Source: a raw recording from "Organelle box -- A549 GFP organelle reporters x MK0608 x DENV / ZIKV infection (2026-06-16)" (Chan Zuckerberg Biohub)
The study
Live A549 human lung adenocarcinoma cells carrying one GFP organelle marker and one mCherry virus reporter are filmed with or without dengue or Zika virus, and with MK-0608 (an inhibitor of viral genome replication) or its solvent DMSO.

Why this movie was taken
It is one field of many, not chosen for what it shows, from well D6: Zika virus plus 30 uM MK-0608. Wells with the same marker are uninfected with DMSO (A6), uninfected with drug (B6) and Zika with DMSO (C6). Top left: GFP-G3BP1, a stress granule marker (maximum projection, perhaps not the cells' whole depth). Top right: label-free phase, one plane. Bottom left: mCherry pAL17, a Zika translocation sensor; from general knowledge, such sensors are anchored in the endoplasmic reticulum and move into the nucleus once cut by viral protease. Bottom right: merge, GFP green, mCherry magenta. Spinning-disk confocal, 0.353 µm per pixel, gamma 0.7, fixed contrast; the brightest parts can saturate. Four frames, at 0, 6, 12 and 18 h after the first; filming began a few hours after virus was added, dose not given. Cells can move, divide or detach unseen between frames. Bleaching, drift and focus are uncorrected.

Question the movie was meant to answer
How are G3BP1 and the Zika sensor distributed in virus-exposed, drug-treated cells, and does either change over 18 h?

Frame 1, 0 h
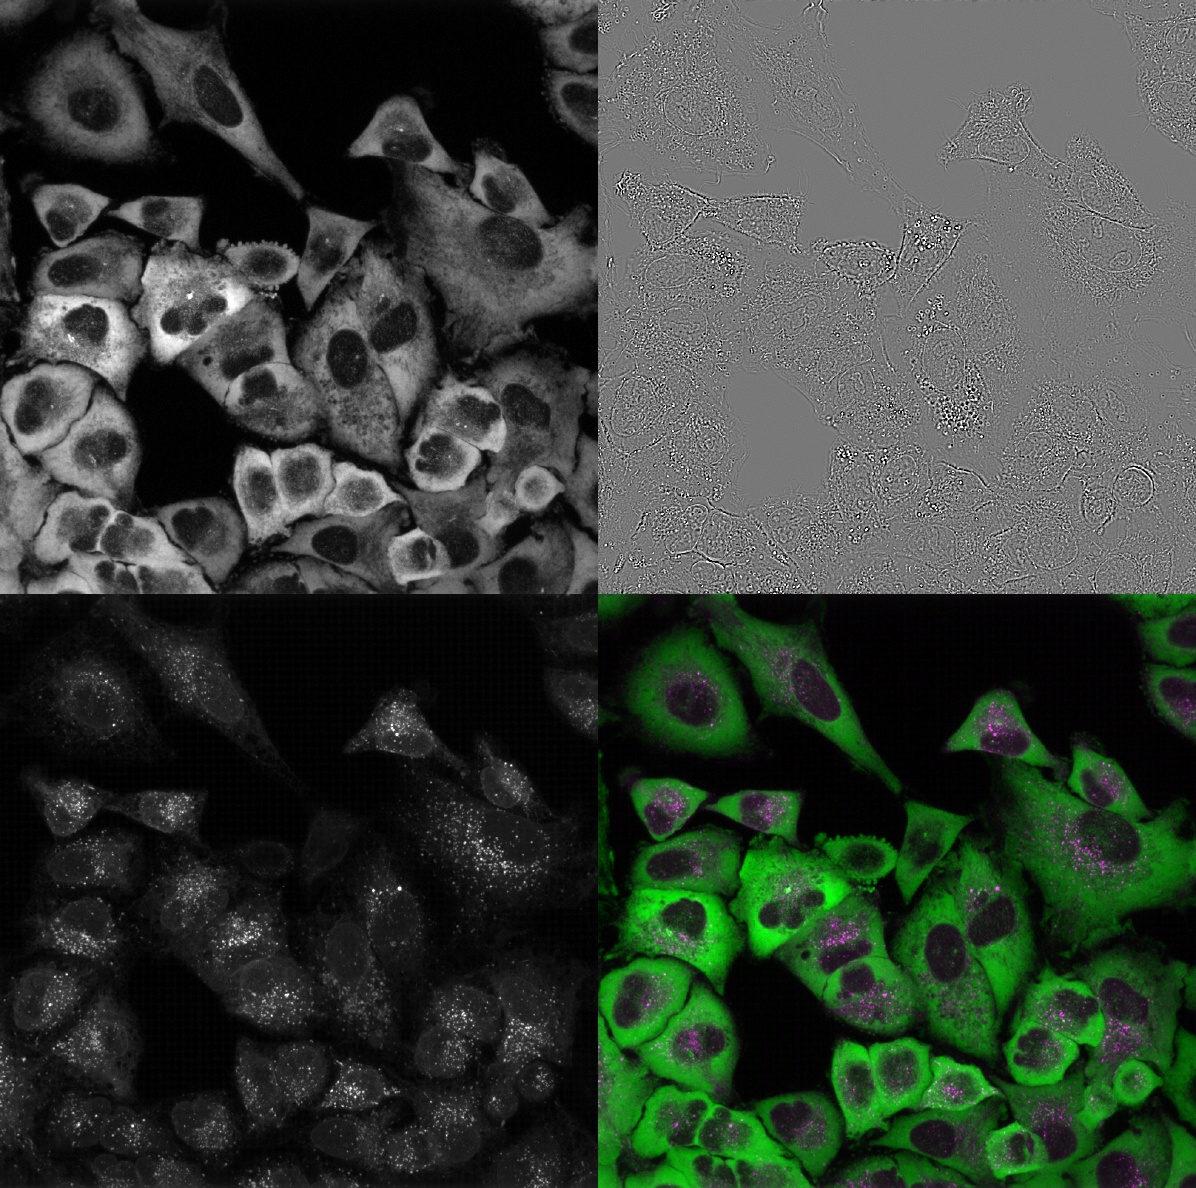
These A549 cells carry two readouts of infection. G3BP1 is an RNA-binding protein that is normally dispersed in the cytosol. When translation stalls, for instance after double-stranded viral RNA activates PKR, it condenses with untranslated mRNA into stress granules, though Zika often blunts this: only about 10% of infected Huh7 cells held granules at 24 h (PMC6613768). The sensor should sit on the ER until Zika's NS2B-NS3 protease cuts it and mCherry enters the nucleus. MK-0608, a nucleoside analogue, should stop the viral polymerase from amplifying genomes; incoming genomes could still be translated, but probably into too little protease to cut much sensor.

A few hours after virus addition, the cells look largely unstressed. G3BP1 fills the cytoplasm smoothly and is excluded from nuclei, with levels differing between cells; only a few small bright foci appear, notably in one cell with a lobed nucleus. Uninfected cells carry similar lone foci, so these are not a response to virus. The sensor is brightest in perinuclear puncta, perhaps because mCherry resists breakdown and accumulates in lysosomes, but a fainter network and a rim around many nuclei show the ER and nuclear envelope pool expected of uncut sensor. The faint haze over many nuclei is equally strong in the uninfected wells, so it does not indicate cleavage; it probably includes ER above and below the nucleus. Two neighbouring small cells have almost no sensor, so they could report little. Most cells are spread and attached, and which ones are infected is unknown.

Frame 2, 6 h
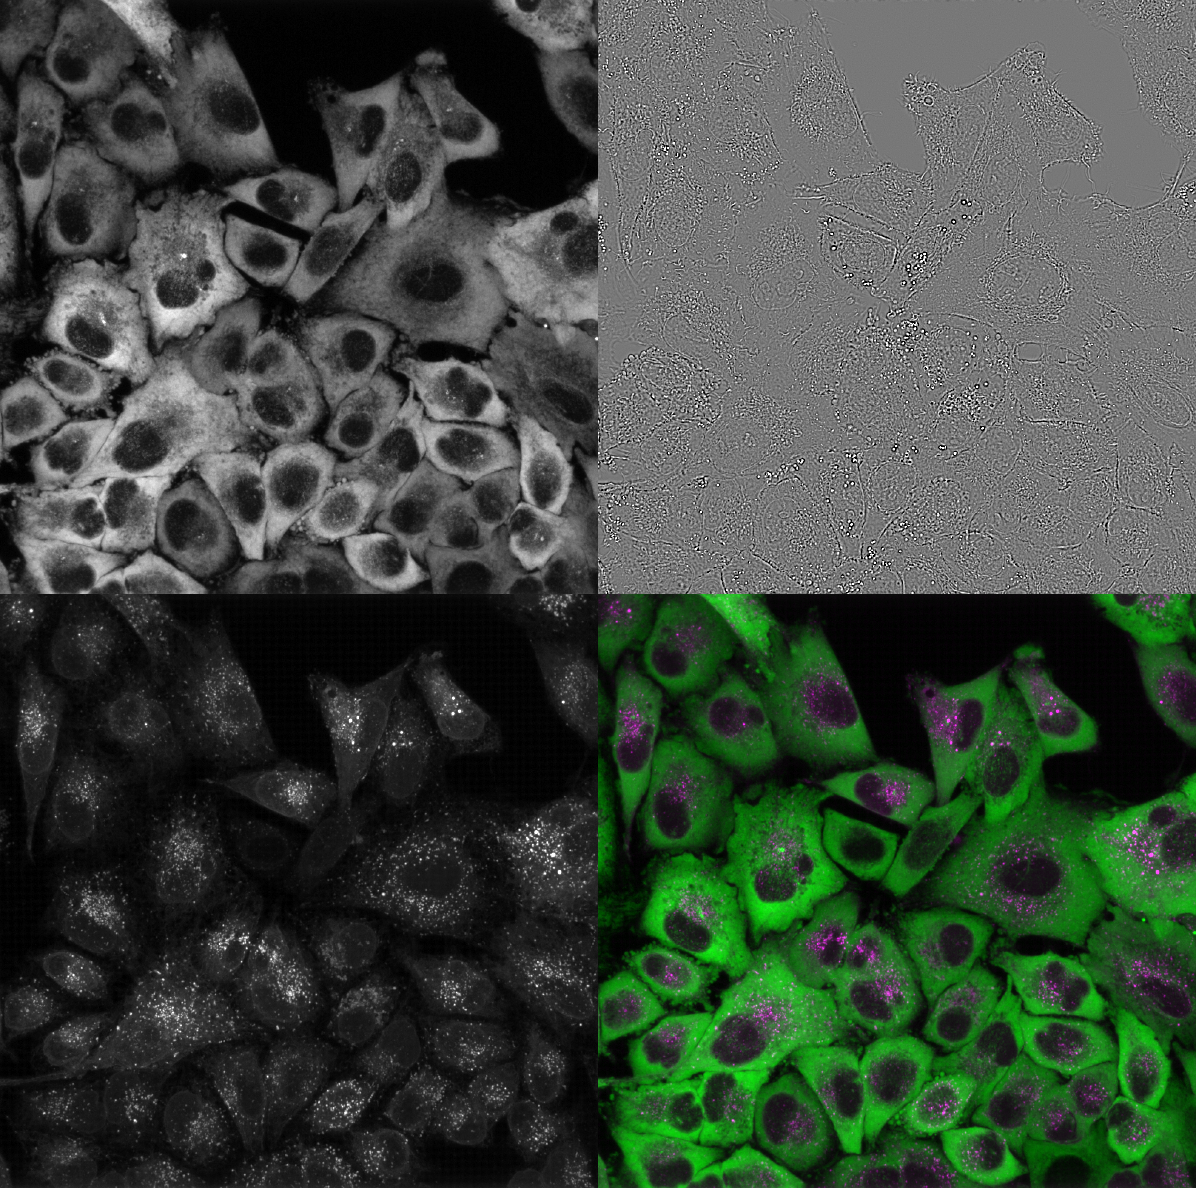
The cells keep spreading and migrating without mounting a stress response or showing clear sensor cleavage. They have closed the large central gap and packed more tightly, with cell-free area falling from about 32% to 17% of the field, so they remain motile and attached. G3BP1 is still smooth in the cytoplasm, with no widespread condensation into stress granules. What looks like the same bright, lobed-nucleus cell and its neighbour each keep a compact focus beside the nucleus. Foci seen at both times in one place could be long-lived G3BP1 aggregates rather than a fresh response, although six-hour sampling could miss granules that form and dissolve.

The sensor remains in perinuclear puncta, more scattered in some of the larger spread cells, with the faint network and nuclear rims of uncut sensor still visible, and no nucleus has clearly filled with mCherry. Protease activity therefore appears too low to detect, but this cannot yet be credited to MK-0608: a Zika field without the drug also has almost no filled nuclei at this time, so infection is probably too early to read in either condition. Cells that never became infected would look the same. The two sensor-poor cells are probably still side by side, now less rounded, and remain uninformative.

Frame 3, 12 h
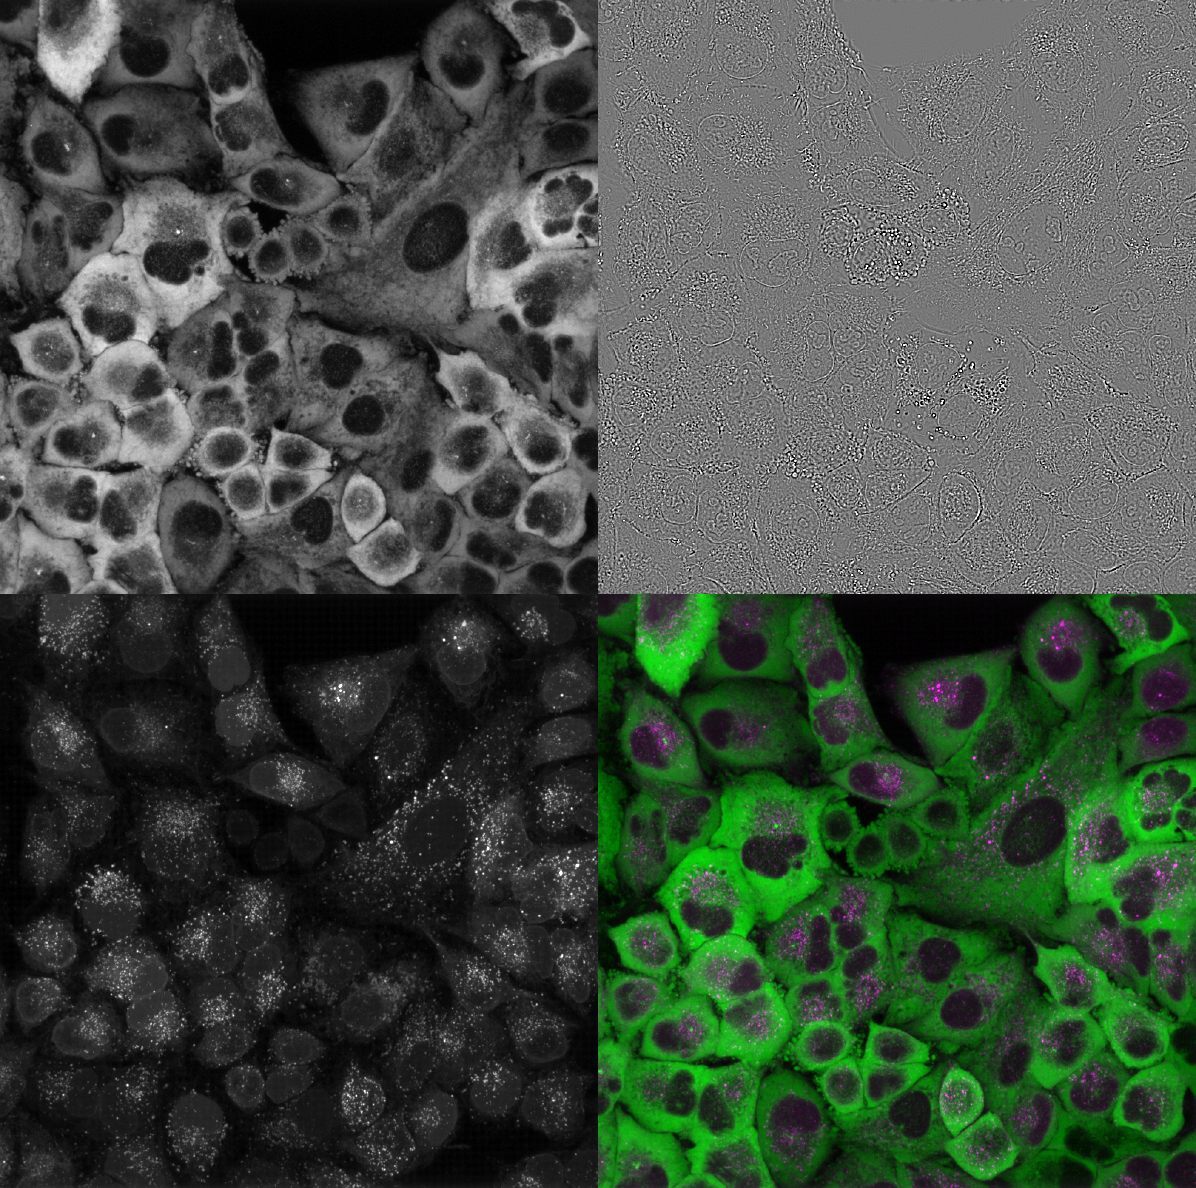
The cells are still growing and moving, with no stress granule response. The two sensor-poor cells have given way to a cluster of four small ones with equally little sensor, so both probably divided unseen. A large spread cell also appears to have become a bright pair. Neighbours have advanced into the remaining gap. G3BP1 stays smooth in the cytoplasm, and the lobed-nucleus cell keeps its single focus, which favours a stable aggregate over a transient granule.

The sensor shows the first signs of cleavage, in a handful of cells. A few nuclei, including two adjacent ones near the gap that are probably sisters, now hold an even mCherry signal above the surrounding cytoplasm and have lost the rim that marks uncut sensor. The typical nucleus has barely changed since 6 h, and the faint haze in most, including the sensor-poor cells, is no stronger than in uninfected wells. Puncta persist. The filled nuclei best fit viral protease made from incoming or incompletely blocked genomes, because uninfected drug-treated fields show almost none; slow leakage or host cleavage should have appeared there too. A Zika field without the drug already has many filled nuclei and many cells with G3BP1 granules by now, so MK-0608 appears to be holding infection back, though these are single fields.

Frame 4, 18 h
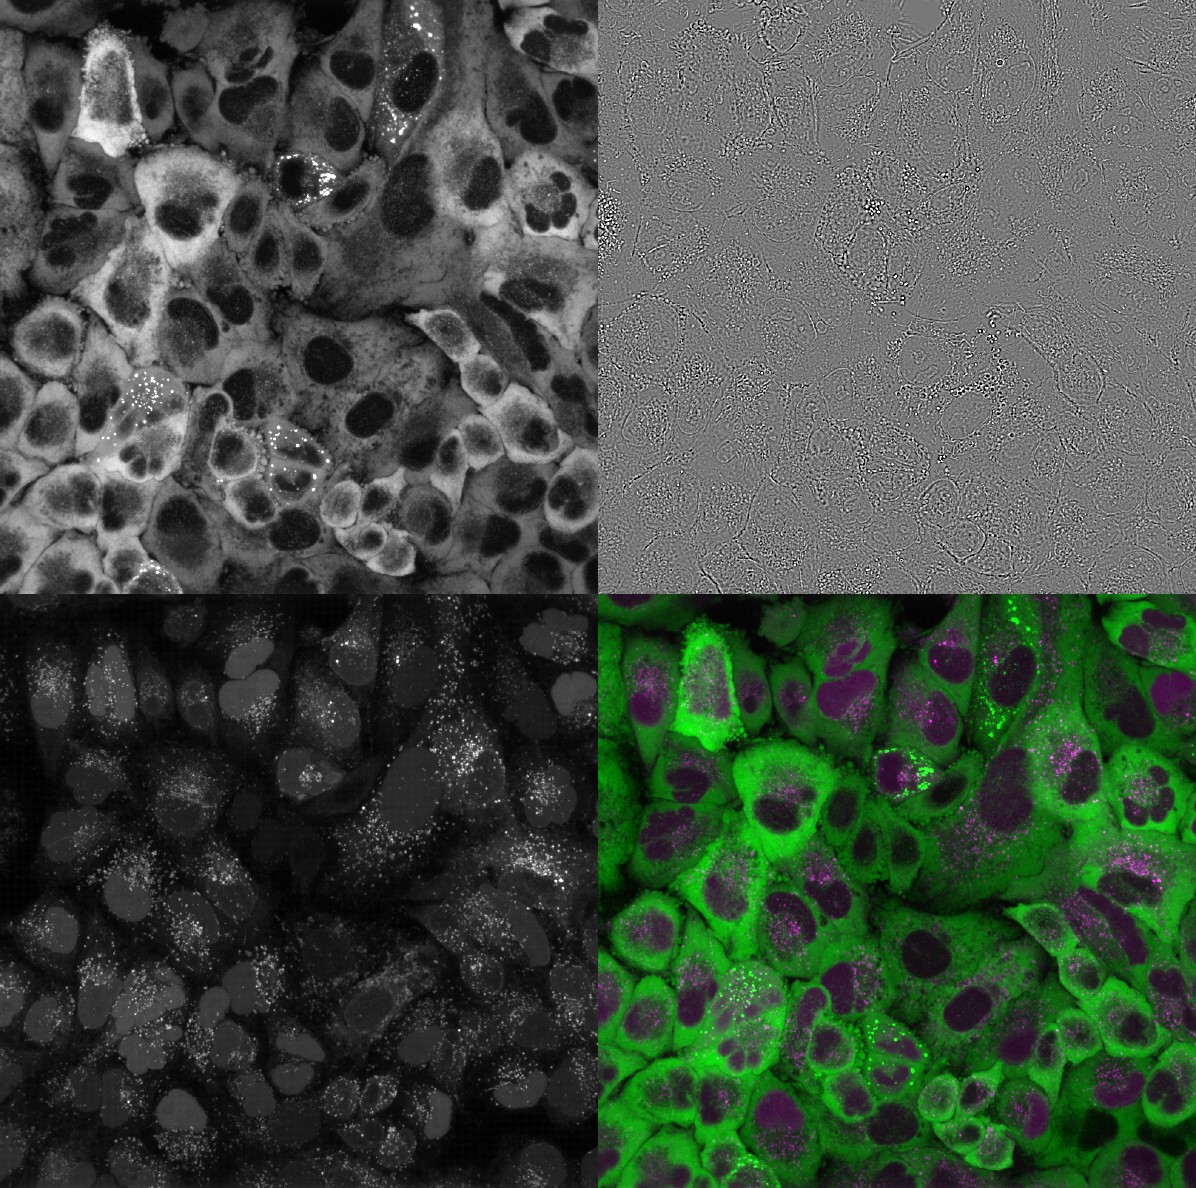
A minority of cells have now condensed G3BP1 into what look like stress granules, the first clear response in this field. About five cells or adjacent pairs carry many bright foci where G3BP1 was smooth at 12 h. In one small cell the foci have merged into large clumps and the surrounding cytosol is depleted, so soluble G3BP1 has probably been drawn into them. Two uninfected drug-treated fields, almost as crowded by now, show no such granules, so neither drug nor crowding alone is a good explanation. Patchy PKR activation by viral RNA that escaped MK-0608 is plausible. The lobed-nucleus cell no longer shows its lone focus, so that was not permanent.

Nuclear mCherry has risen in many cells, strongly in some: from a few clearly filled nuclei at 12 h to more than twenty, with the nuclear rim of uncut sensor lost. It stays low in the sensor-poor cluster, which has little sensor to release. Because uninfected wells show no comparable filling, viral protease is the likely cause. Granules sit mostly in cells with raised nuclear mCherry, some among the brightest, but many filled nuclei belong to cells without granules. At one such site a probable 12 h predecessor already had a mildly filled nucleus and smooth G3BP1, so cleavage may come first and granules follow in a subset. Puncta persist, and the cells have nearly closed the gap, so most remain attached.

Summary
G3BP1 reports translational stress by moving from the cytosol into stress granules, while the sensor should release mCherry to the nucleus once the Zika protease cuts it. MK-0608 should limit both by blocking genome amplification.

At 0 and 6 h the cells spread and migrated with smooth cytoplasmic G3BP1, a few isolated foci, and sensor in bright perinuclear puncta plus a faint ER-like network and nuclear rim. By 12 h they had packed more tightly, and two sensor-poor cells had given way to four, probably by unseen division. G3BP1 stayed smooth, but a handful of nuclei had filled with mCherry. By 18 h more than twenty nuclei were clearly filled, and about five cells or adjacent pairs carried many G3BP1 foci, probably stress granules. One small cell had apparently drawn much of its soluble G3BP1 into large clumps. Most cells stayed attached and nearly closed the gap (cell-free area fell from about 32% to 5%), so any stress or infection had not caused obvious cell loss.

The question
Largely answered. Both markers change late. G3BP1 is smooth and cytoplasmic from 0 to 12 h, then condenses in a minority of cells at 18 h. Sensor puncta persist throughout, with nuclear filling in a few cells at 12 h and many at 18 h, though unevenly. Bleaching would lower mCherry, so it cannot explain this rise. One uninfected field with DMSO and two with drug showed almost no filled nuclei and no comparable granules at any time, so leakage, host cleavage, drug or crowding alone are unlikely causes. A Zika field with DMSO showed both changes widely by 12 h, and a second field of this well repeated the late, partial response. The drug therefore appears to delay and reduce infection rather than abolish it, which fits other work in Vero cells, where 7-deaza-2'-C-methyladenosine, the same compound, cut Zika RNA by 1.7 log10 at 22 µM and 3.9 log10 at 45 µM or more (PMC4862633). Only one well per condition was filmed, so replicate wells, staining for viral protein and shorter intervals to time granule onset are still needed.

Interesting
1. Granules appear in isolated cells and adjacent pairs, mostly with raised nuclear mCherry, yet many filled nuclei belong to cells without granules. Protease activity may have to build up before granules form, or Zika may suppress them in most infected cells. The patchiness is clear, the order is a guess from one likely precursor cell. Frequent imaging of both markers, with double-stranded RNA and phospho-PKR staining, would test this.

2. The brightest sensor sits in perinuclear puncta throughout, with or without virus, while the fainter ER network and nuclear rim give way to filled nuclei. Lysosomes may collect sensor turned over from the ER, where mCherry resists breakdown, leaving the faint ER pool as the part that reports cleavage. The puncta are certain, their identity is not. LysoTracker and LAMP1 or ER co-labelling would identify them; a protease-resistant sensor would show whether nuclear mCherry needs viral cleavage.

3. Several cells have lobed or apparently multiple nuclei, already at 0 h, and uninfected cells without drug have them too, so neither virus nor drug is needed to explain them. Failed division or A549 genome instability could produce them. I am fairly sure of the shapes, not the cause. DNA and lamin labels with time-lapse through mitosis, compared across all four wells, would test this and show whether infection adds to the lobing.

